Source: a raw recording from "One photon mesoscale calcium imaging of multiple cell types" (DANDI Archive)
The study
One-photon widefield imaging of the dorsal cortex of mice with GCaMP6 in one neuron class: excitatory neurons (awake or anaesthetized), or PV, SOM or VIP inhibitory interneurons (awake). The collection was made so that cortex-wide activity can be compared across brain states and cell types.

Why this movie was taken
It is one of the awake VIP interneuron recordings (mouse VIP11). No stimulus or behaviour is recorded, and it was not chosen for its content, so it may be uneventful. Both hemispheres are seen from above, front at the top; the picture may be mirrored. Left: fluorescence at 470 nm excitation, blood vessels dark. Right: 470 nm dF/F minus 395 nm (largely calcium-insensitive) dF/F, each against the pixel's median in this clip; brighter is more calcium, black -3.3%, white +13.6%. GCaMP6 reports pooled activity; single cells are not resolved. Vessel-shaped changes and flicker outside the brain are residual blood or movement signals. Raw rate 10 Hz, three frames averaged, so 0.3 s per frame; 200 frames, 0 to 59.7 s, an excerpt of a longer run. Smoothed 1.5 px, dim and saturated pixels damped, no motion or bleaching correction. Scale not reliably recorded.

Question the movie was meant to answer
Does pooled VIP interneuron calcium change across the dorsal cortex of an awake mouse, and if so where, when, and how alike in the two hemispheres?

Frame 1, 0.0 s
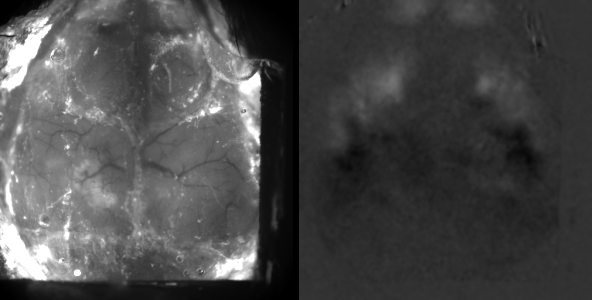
VIP interneurons, a sparse inhibitory class concentrated in the upper cortical layers, supply the GCaMP6 signal here. In other work they mainly inhibit SOM interneurons, which releases pyramidal cell dendrites from inhibition. Acetylcholine, serotonin and long-range cortical input recruit them, so they often become active with arousal, locomotion or whisking. The movie asks whether their pooled calcium changes across the dorsal cortex of an awake mouse, and whether the two hemispheres, linked through the callosum and sharing neuromodulatory input, change together. Pooled fluorescence includes neuropil and lags spiking, so it cannot resolve single cells or fast firing.

At the start, the VIP population is regionally divided rather than uniformly active. Calcium is modestly above its clip median in paired frontolateral territories, probably motor cortex, and in a fainter pair near the frontal edge that could be frontal pole or olfactory bulb. It is below median in paired lateral zones just behind, probably somatosensory cortex, while medial and posterior cortex sit near or slightly below median. The patches roughly mirror each other and do not trace the vessels, which favours neural activity over residual blood signal, though uncorrected hemodynamics could contribute to the dips. Whether activity is rising or falling cannot be judged from one frame.

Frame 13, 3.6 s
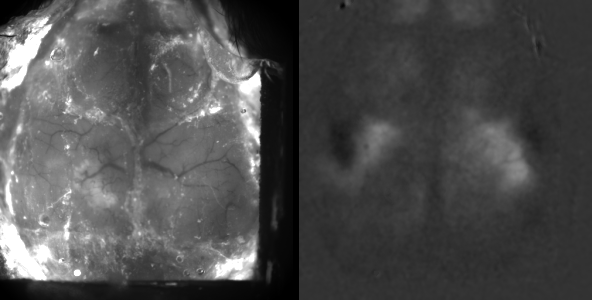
VIP activity moves from frontal to parietal cortex in both hemispheres, so the population is recruited region by region, not by one uniform arousal signal. The paired frontal territories, probably motor cortex, brighten to a maximum at about 0.6 to 1.2 s, then fade over roughly two seconds to near median. As they fade, VIP cells farther back, probably in somatosensory cortex, become active: on one side by 2.1 s, in both by 3.0 s, and most strongly now.

In brain slices, motor cortex axons preferentially excite VIP over SOM cells in somatosensory cortex [PMC9613627], so a relay is possible, but sensory feedback from an unrecorded movement would fit too. The order alone cannot separate these, and slow GCaMP6 decay prolongs the frontal phase.

The hemispheres agree in timing more than in extent. The right-hand patch is wider and comes to cover most of the earlier dip. The left lateral zone first joins the frontal phase, rising above median by about 0.6 to 1.2 s, then sinks again to its lowest near 2.7 s while the right is already rising. Weaker local VIP activity or delayed blood absorption could cause that second dip. The pair at the frontal edge barely changes.

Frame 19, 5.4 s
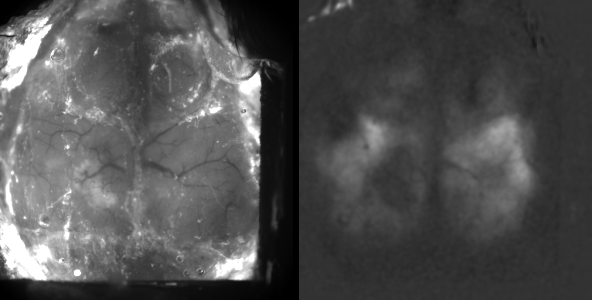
VIP recruitment now spreads through much of posterior cortex, while the first somatosensory foci stay active. By 3.9 s calcium has risen together in medial strips beside the midline, probably retrosplenial cortex, and farther back, probably in visual areas, then holds there for about a second. The strongest lateral foci ease around 4.8 to 5.1 s, then rise again by 5.4 s, suggesting renewed drive, not simple GCaMP6 decay. In other work, cholinergic input during arousal or locomotion recruits VIP cells this broadly; that could explain it here, as could spread through cortical connections. Flicker at the preparation's edge late on hints at movement but does not establish it.

Both hemispheres join together, but the left keeps a weak central zone. It overlaps a patch of high resting fluorescence, which could shrink dF/F, so VIP cells there need not be quieter. The lateral dips largely recover, while the frontal-edge pair fades. A vessel-shaped dark line on the right shows some residual blood signal.

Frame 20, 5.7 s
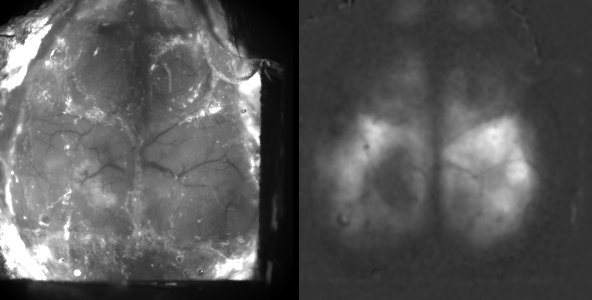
VIP interneurons across posterior cortex receive a strong, nearly synchronous burst of drive: within one 0.3 s step, calcium climbs sharply in both hemispheres, largely where it was already raised. This confirms the renewed drive suspected at 5.4 s, and a rise this fast fits spiking better than slower blood-volume change. Gains are largest in probable somatosensory cortex, about 5 percentage points at the right anterior focus, with separate lateral and posterolateral foci on the right, while most frontal cortex rises only slightly. The frontal-edge pair also brightens again, so its fade was temporary.

Both sides joining within one frame favours shared input, perhaps cholinergic or movement-related, though fast callosal coupling is possible. The edge flicker seen at 5.4 s has subsided, so a brief movement may have preceded the surge, but none was recorded.

On the left, the weak central zone joins in the same step, but by only about 1 point, as little as the cortex just behind it and well under half the gain at its lateral rim. VIP cells there therefore seem to follow the shared drive with a scaled-down signal, through local expression, background or truly weaker recruitment.

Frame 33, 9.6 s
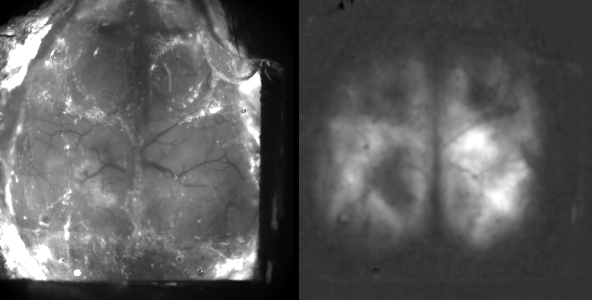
VIP interneurons keep posterior cortex active for about four seconds after the surge, while the strongest drive shifts between regions. On the right, the anterior focus, probably somatosensory, peaks around 6.3 to 6.9 s, then narrows toward the midline. From 7.8 s a posterolateral focus regains strength, perhaps in parietal association or higher visual cortex, and by 9.6 s it rivals the anterior one. Foci that fade and brighten again imply continuing local input rather than slow GCaMP6 decay alone.

Probable motor VIP cells briefly move the opposite way: paired frontal patches fall below median while parietal activity peaks. By 9.0 to 9.6 s, calcium rises around them and along the lateral margins in both hemispheres, as if a broader arousal- or movement-linked drive were joining. Reduced VIP firing or residual blood absorption could explain the dips.

The left hemisphere follows this late spread, including a strip behind its weak central zone, but more weakly. The zone's boundary still holds, while the frontal-edge pair has faded.

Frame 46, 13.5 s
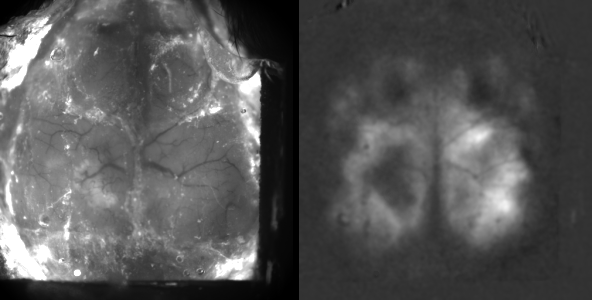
VIP activity first completes its broad spread, then contracts back into posterior cortex, so the wider drive suspected at 9.6 s is short-lived. At about 10.5 s the paired frontal patches, probably motor cortex, rise above median on both sides and the left frontolateral margin peaks near 5%. From about 11.4 s calcium falls at the lateral margins, and by 13.5 s the frontal patches again stand out dark, close to median. The frontal-edge pair drops below median during the peak and recovers by about 13.5 s.

Within this peak the left gains most. VIP cells just in front of the weak central zone, probably somatosensory, climb to about 10% at 10.5 s and weaken by 11.4 s, while the right anterior focus is already shrinking. Local or sensory input on one side, perhaps from one side of the body, was probably added to a drive that the frontal cortex of both hemispheres shared, though no movement was recorded.

On the right, the anterior focus narrows to a band beside a large vessel, whose absorption may sharpen its edge, while the posterolateral focus stays strong. Persistence several seconds after the surge implies continuing drive there. The left weak zone keeps its boundary throughout.

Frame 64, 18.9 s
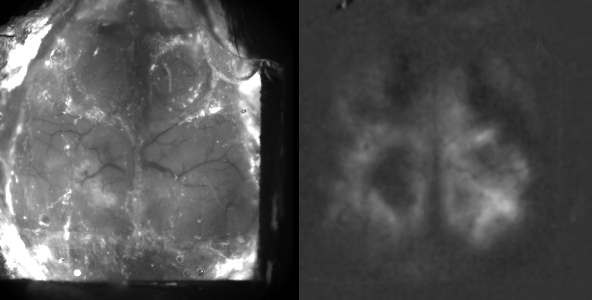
VIP interneurons in posterior cortex pass through two more waves of drive and then lose most of it. On the right, the anterior focus, probably somatosensory, eases until about 14.1 s, then strengthens again to a plateau at about 15.0 to 16.2 s, while the posterolateral focus holds nearly steady, so the two regions are driven at least partly independently. Calcium around the left weak zone and at the lateral margins also rises modestly by 16.2 s, suggesting a weaker shared input added to the strong local one.

After a brief lull, a second pulse at 17.4 s raises the right anterior and posterolateral foci within one 0.3 s step, and left anterior and posterior cortex with them, so drive reaches both regions and both hemispheres together. The activity then declines from 17.7 s and collapses by 18.9 s, when the anterior focus is a small remnant and the posterolateral focus again leads. A drop this quick probably means that VIP firing there fell and GCaMP6 signal then decayed.

The paired frontal dips become shallower during both waves and deepen as each ends, so probable motor VIP cells are not consistently opposed to parietal ones, as the earlier surge might have suggested. Delayed blood absorption could still contribute to the late dips.

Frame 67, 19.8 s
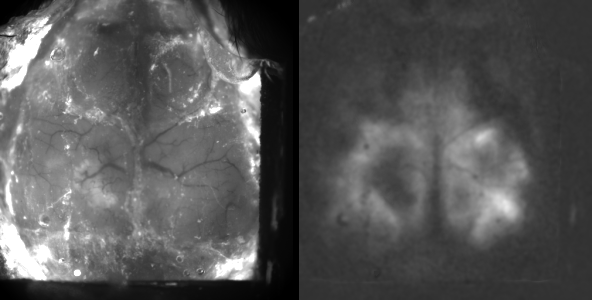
VIP interneurons in both hemispheres are driven again within a second of the decline, so the fall at 18.9 s was a pause rather than a return to rest. The paired frontal dips, probably in motor cortex, become shallower first, at 19.2 s, while the right posterolateral focus eases slightly. Calcium then climbs across posterior cortex on both sides at 19.5 and 19.8 s, and the right anterior and posterolateral foci strengthen together.

VIP cells beside the midline in front of these foci, probably in medial motor or cingulate cortex, now join in. That strip was raised mainly on the right and becomes nearly symmetrical, while lateral frontal cortex stays low. This bilateral rise favours shared input, perhaps cholinergic or movement-related, acting on regions that still differ in local drive or responsiveness. Flicker at the preparation's edge could reflect slight movement, but no behaviour was recorded.

The left weak zone takes part, gaining about 1.3 points, as much as the cortex medial to and behind it and somewhat less than its lateral rim. It still looks dark because it lacks the sustained elevation around it, so VIP cells there share the fast drive even if their signal is locally reduced.

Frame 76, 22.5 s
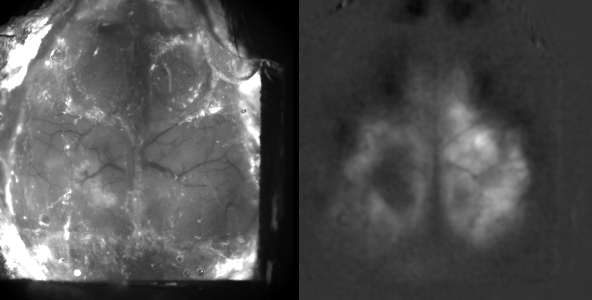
VIP activity changes from a shared bilateral rise to a mainly right-sided event. Calcium eases across both hemispheres until 21.0 s, while the right posterolateral focus stays strong. By 21.6 s VIP cells across the right anterior region, probably somatosensory, brighten together, so the narrow focus beside the large vessel becomes a broad patch. The cortex just in front, probably medial motor, joins and stands out by 22.2 s, ending the near symmetry of the midline strip. The posterolateral focus meanwhile weakens, again showing separate regional drive.

The left hemisphere answers only with a small anterior spot at 21.6 s, which fades by 22.2 s. Coupled somatosensory and motor recruitment on one side would fit a limb or trunk movement, or local corticocortical input, better than a uniform cholinergic pulse, though no behaviour was recorded.

The frontal dips deepen bilaterally, and the frontal-edge pair falls well below median by 22.2 to 22.5 s. Reduced VIP firing is possible, but residual blood or movement signal could also explain this, especially as edge flicker returns.

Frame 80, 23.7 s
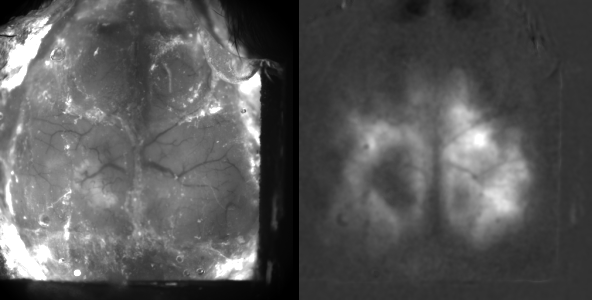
VIP interneurons in both hemispheres are recruited again, turning the mainly right-sided event into a bilateral one within about a second. Calcium rises in two steps. At 23.1 s it climbs across right posterior cortex and in probable medial motor cortex, and more weakly around the left weak zone. After a brief plateau, it jumps at 23.7 s in the right anterior and posterolateral foci and in left anterior cortex, probably somatosensory. The medial motor patch does not join this second jump, so motor and sensory VIP cells are no longer rising together. Motor-to-sensory input or sensory feedback could produce that order, with shared neuromodulatory drive added.

The paired frontal dips vanish, as in earlier bilateral rises, while the frontal-edge pair stays dark, so the two probably have different causes. Faint edge outlines at 23.7 s suggest slight movement, but the broad regional gains are unlikely to be motion alone. The left weak zone rises by only about 1 point, like the cortex just behind it, while left anterior cortex gains about 4.

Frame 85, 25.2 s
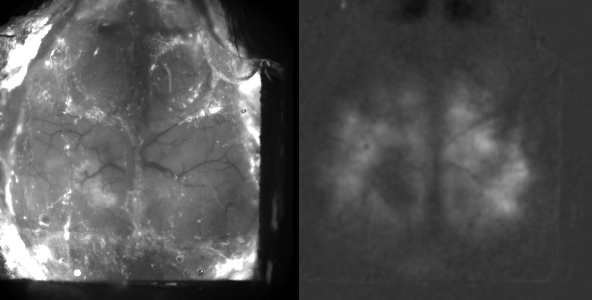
The shared drive to VIP interneurons ebbs from posterior cortex within about 1.5 s, so the jump at 23.7 s was a brief pulse, while frontal and lateral cortex is driven a little longer. The right anterior and posterolateral foci and medial posterior cortex, probably retrosplenial and visual, all fall from 24.0 s. Meanwhile the paired frontal territories, probably motor cortex, climb to about 2% above median on both sides at 24.6 s, and lateral cortex, probably somatosensory, peaks or holds with them on both sides. Everything then drops by 25.2 s. Opposite trends at the same moment mean that input shifted forward and outward, since GCaMP6 decay alone would lower all regions.

Regions do not fade equally. The right anterior focus, probably somatosensory, loses its dominance and is matched by the posterolateral focus by 25.2 s. The left anterior focus fades while more lateral cortex keeps its signal, so the remaining activity becomes lateral in both hemispheres. This probably reflects persistent local or sensory input after a shared pulse ends.

The paired frontal dips do not return, unlike after earlier declines, so they are not a fixed consequence of falling parietal activity. The frontal-edge pair stays dark although the edge outlines weaken, so brief movement alone does not readily explain it.

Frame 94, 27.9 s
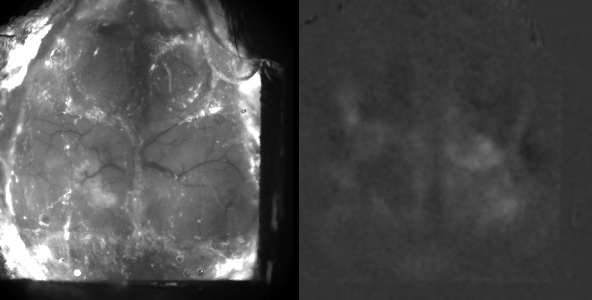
VIP interneurons lose most of their drive across posterior cortex by 27.0 s, then a single right-sided region is recruited again. The right anterior focus, probably somatosensory, sinks close to median by 26.4 to 27.0 s, while the posterolateral focus and left lateral cortex fade more slowly. By 27.6 s the anterior focus returns as a compact patch while the posterolateral one keeps weakening, and it is already dimmer by 27.9 s. Starting from near-median calcium, this rise must be new input rather than lingering GCaMP6 signal, and its confinement favours local or sensory drive over a broad neuromodulatory pulse. The left answers with little more than a small anterolateral spot.

The left weak zone almost merges with its surroundings once they quiet, so it looks poorly responsive rather than actively suppressed. The frontal-edge pair recovers by about 26.4 to 27.0 s. Cortex lateral to the right anterior focus, active at 25.2 s, dips below median by 27.9 s, through reduced VIP firing or delayed blood absorption.

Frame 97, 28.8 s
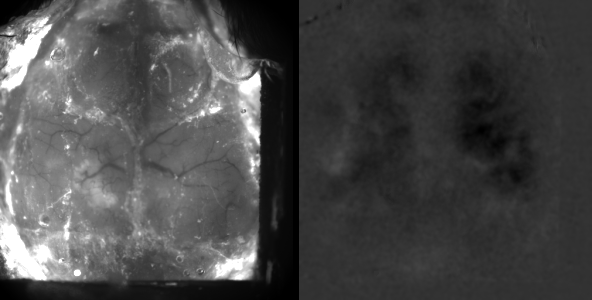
VIP interneurons in both hemispheres lose calcium across frontal and anterior parietal cortex, and the right-sided recruitment of 27.6 s ends within about a second. By 28.2 s the signal is already below median in front of the right anterior focus. The dip then deepens backward, replacing most of the focus by 28.5 s, joining the lateral dip seen at 27.9 s and reaching about 2% below median by 28.8 s. The left darkens more weakly, keeping only a small lateral spot.

The likeliest cause is lost excitatory drive. The clip median is not a resting baseline, and long activity raises it most where VIP cells were most active, so a fall below it need not mean active inhibition; these cells may simply be returning to rest. The right posterolateral focus merely fades to near median and midline cortex hardly changes, so the withdrawal is regional. It could reflect a lull in sensorimotor input, though behaviour is unrecorded.

Streaky texture within the right dip suggests that delayed blood absorption contributes, so its depth may exaggerate the drop in VIP activity.

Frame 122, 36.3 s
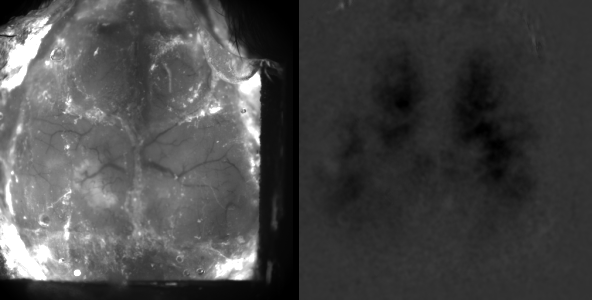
VIP interneurons enter a prolonged low state broken by one brief frontal-to-parietal event, with the two hemispheres now more alike. The lateral parietal dips, probably somatosensory, persist while small frontal spots, probably motor, brighten, first on the left at 30.0 s and on both sides by 31.2 s. By 32.4 s the decline covers much of posterior cortex, deepest at the former right anterior focus and sparing the midline.

At 33.0 s both frontal territories light up within about 0.6 s, more strongly on the left, together with lateral spots. As they fade, the former right anterior focus climbs from about 3% below median to just above it at 33.6 s, and medial posterior cortex recovers by 33.9 s. The order resembles the opening of the movie but is far weaker, so a motor-to-sensory relay or sensory feedback could again apply. The paired frontal territories then darken strongly by 35.1 s and ease slightly by 36.3 s, while the right dip again reaches into the former anterior focus.

This bilateral pattern could reflect shared loss of arousal- or movement-linked drive, with local inputs setting each region's timing. Vessel outlines and edge flicker at 32.4 s suggest that blood and movement signals contribute.

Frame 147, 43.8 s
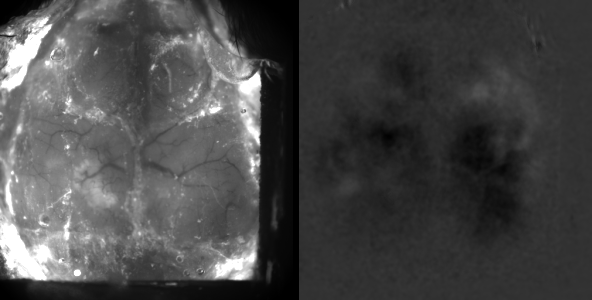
VIP interneurons stay in the low state, but weak, brief recruitment moves between regions and the hemispheres diverge again, so the likeness seen at 36.3 s was temporary. The paired frontal dips, probably motor cortex, become shallower by 37.5 s. At 37.8 to 38.1 s VIP cells in left medial frontal and left lateral parietal cortex then rise above median, while the right frontal territory stays low until about 39 s. The right anterior focus, probably somatosensory, remains low and the right posterolateral region joins it, deepest near 40.2 s. Meanwhile small left lateral and frontal spots brighten, with a weaker right lateral partner at 39.6 s.

Calcium partly recovers at the right anterior focus by 41.4 s as both frontal territories darken. A left lateral spot brightens at 42.3 s. Right frontal VIP cells follow at 42.6 s and by 42.9 s peak near 4%, with the right lateral margin joining and the left frontal cortex answering only faintly. Right frontolateral activity outlasts the rest to 43.8 s, while right posterior cortex falls again.

Local corticocortical or sensory input fits these one-sided events better than a shared neuromodulatory pulse. The deepest dips occupy the formerly most active regions. Long activity there raises the clip median, so ordinary rest would look like a deficit, although reduced VIP firing or residual blood signal could add to it.

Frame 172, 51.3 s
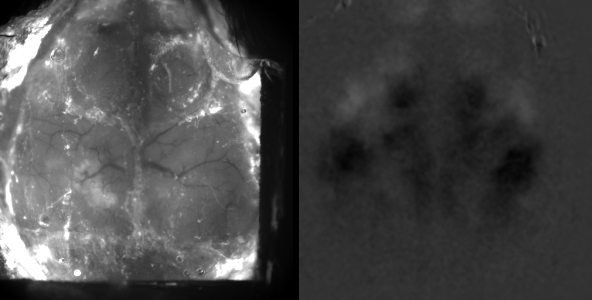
VIP interneurons fall back into bilateral coordination, so the one-sided activity at 43.8 s was transient. At 44.1 s, within one 0.3 s step, frontolateral VIP cells, perhaps in orofacial motor or sensory cortex, become active on both sides. By 45.0 s they still are, while medial frontal and lateral parietal cortex, probably medial motor and somatosensory, sit below median. By 46.2 s this recruitment has shrunk to a right-sided remnant and the medial frontal dips deepen. They reverse into paired bright spots by 47.4 s, with lateral parietal spots alongside, then fade, as low calcium extends through medial parietal cortex until 50.1 s. At 51.0 to 51.3 s the frontolateral rise and both pairs of dips return, nearly mirror-symmetric, with the frontal-edge pair also raised.

This recurring arrangement suggests a shared network state, perhaps callosally coupled or tied to an unrecorded facial movement, rather than uniform arousal. Reversal within about a second favours changing VIP firing, although mottled texture suggests blood deepens the dips. Medial and lateral frontal VIP populations can therefore move oppositely, as if they served different parts of the body or different motor functions.

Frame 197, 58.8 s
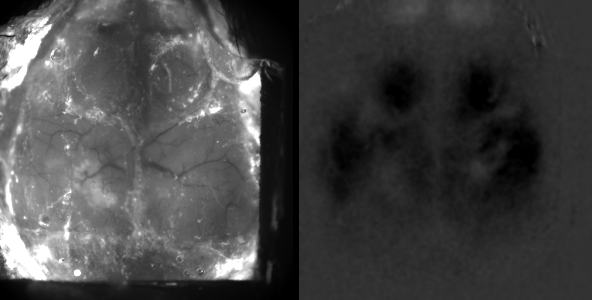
VIP interneurons give one strong, brief and nearly mirror-symmetric burst, then fall in steps into a deeper bilateral low state. At 51.9 s, within one 0.3 s step, the arrangement at 51.3 s reverses: the paired medial frontal dips, probably motor cortex, become bright patches that peak near 3% at 52.5 s, and lateral parietal spots, probably somatosensory, brighten over the front of the lateral dips. Matched onset on both sides favours shared sensorimotor drive, perhaps from an unrecorded facial movement. Posterior cortex does not follow as it did after the opening frontal activity, so frontal activation does not by itself ensure posterior recruitment.

The burst has mostly faded by 53.7 s, and the same territories are below median by about 54.3 s. The decline is interrupted by a short right-sided event in anterior parietal cortex at 54.9 s and by small rises in anterolateral sensorimotor cortex on both sides, strongest at 57.0 s, when the left lateral dip also eases. Frontal and lateral dips are then very deep from about 57.6 to 58.8 s, especially laterally on the right. Delayed blood absorption may contribute, especially in the streaky right dip, but deepening this long after one burst suggests that VIP firing also fell.

The frontal-edge pair stays mildly raised from about 51 s and fluctuates from frame to frame, through the burst and the low alike, so it does not follow frontal cortex.

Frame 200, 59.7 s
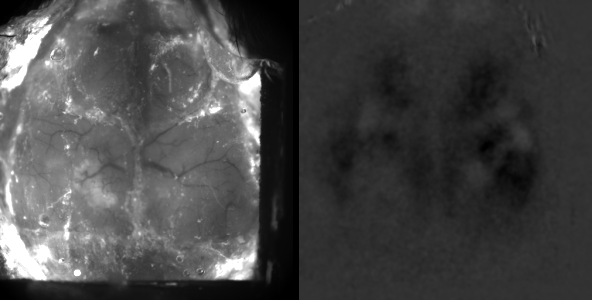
VIP interneurons begin to leave the deep low state in both hemispheres as the clip ends. The paired medial frontal dips, probably motor cortex, grow shallower within 0.9 s, the left ahead of the right. The largest gain is at the front of the right lateral dip, probably somatosensory, which climbs about 3 points to near median. Beside it, VIP cells in probable anterolateral sensorimotor cortex return to about median, flickering on the left from 59.1 s and visible on both sides by 59.7 s. This looks like returning excitatory drive, though midline and branching vessel outlines at 59.1 s show that blood or slight movement contributes.

Recovery is regional and less symmetrical than the fall: the rest of the right lateral dip and a small remnant at the former anterior focus stay low. The frontal-edge pair drops back, but within its usual frame-to-frame fluctuation, so no link to frontal recovery can be drawn.

Over the minute, pooled VIP calcium clearly changes: strong posterior activity, dominant on the right, gives way after about 27 s to a lower state with brief frontal and lateral events. Timing is often shared between hemispheres, amplitude less so; the cause remains unrecorded.

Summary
VIP interneurons mainly inhibit SOM cells in other work, so their recruitment could release pyramidal dendrites from inhibition; this movie shows only pooled VIP calcium. At 0 to 1.2 s, paired frontal territories (probably motor cortex) were active. Activity then moved to parietal cortex by 3.6 s, and a nearly synchronous surge at 5.7 s spread through posterior cortex on both sides. Until about 27 s VIP cells there were driven repeatedly, most strongly in two right-hemisphere foci that rose and fell partly independently. Shared pulses (17.4, 19.8, 23.7 s) alternated with right-sided events (21.6, 27.6 s), and as the last shared pulse ended activity moved to frontal and lateral cortex (24.6 s). From 28.8 s calcium stayed low, interrupted by brief events: frontal then parietal at 33.0 to 33.9 s, right frontal at 42.6 to 42.9 s, frontolateral on both sides from 44.1 s and at 51.3 s, and a nearly symmetric burst from 51.9 s. Recovery from a deeper low was starting at 59.7 s. The opening frame was already near or below median posteriorly, so the active period was an episode, not simply the start of a bleaching decline. Another VIP mouse in the same collection shows a similar broad posterior surge after a mostly quiet start.

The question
The movie answers partly. VIP calcium clearly changes: posterior cortex is near or below median at 0.0 s, strongly raised at 9.6 and 23.7 s, and low at 36.3 and 59.7 s. Changes are regional, with posterior activity dominating the first 27 s and brief frontal and lateral events later. The hemispheres share timing closely: their average signals correlate at about 0.98, and their frame-to-frame changes at about 0.85 with no measurable lag, although local events at 38 and 42.9 s were one-sided. They share amplitude less: in the active period the hemisphere pictured on the right averages about 3% and the left about 2%. A left central zone follows the fast pulses at about half the size of its surroundings and shows only a third of their sustained rise. Unequal expression or background could cause some of this. The brain image hardly shifts, so movement of the picture does not explain the large changes. The cause is unknown without behaviour, areas are inferred, and residual blood signal makes the dips less certain than the rises. One minute from one mouse cannot show what is typical.

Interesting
1. Frontal activity preceded parietal or posterior recruitment strongly at 0 to 5.7 s and weakly at 33.0 to 33.9 s, but not at 44.1 or 51.9 s. Posterior VIP cells may need a permissive state, such as cholinergic tone, as well as motor input, which in slices does excite somatosensory VIP cells [PMC9613627]. Confidence is low, with few cases. Test: record pupil, whisking and locomotion, stimulate motor cortex across states, and block acetylcholine receptors locally.

2. The right anterior and posterolateral foci traded dominance (9.6, 15.3 to 18.9, 25.2 s) yet rose together at 17.4 and 23.7 s, suggesting separate drives plus a shared one within one VIP population. I am confident in the partial regional independence, not its source. Test: map areas with sensory stimuli, silence candidate inputs, and confirm with two-photon imaging of VIP cells.

3. The frontal-edge pair moved apart from the rest of the cortex. In the first 27 s it fell when posterior activity rose, best matched about 1 s later (correlation about -0.7), and it also darkened during the surge in the other VIP mouse; later it no longer followed posterior or frontal cortex. Its position fits olfactory bulb, and an inverse, delayed signal could be residual blood as easily as sniffing-related VIP activity. Confidence is low. Test: record respiration, check anatomy and expression histologically, and image GFP control mice.

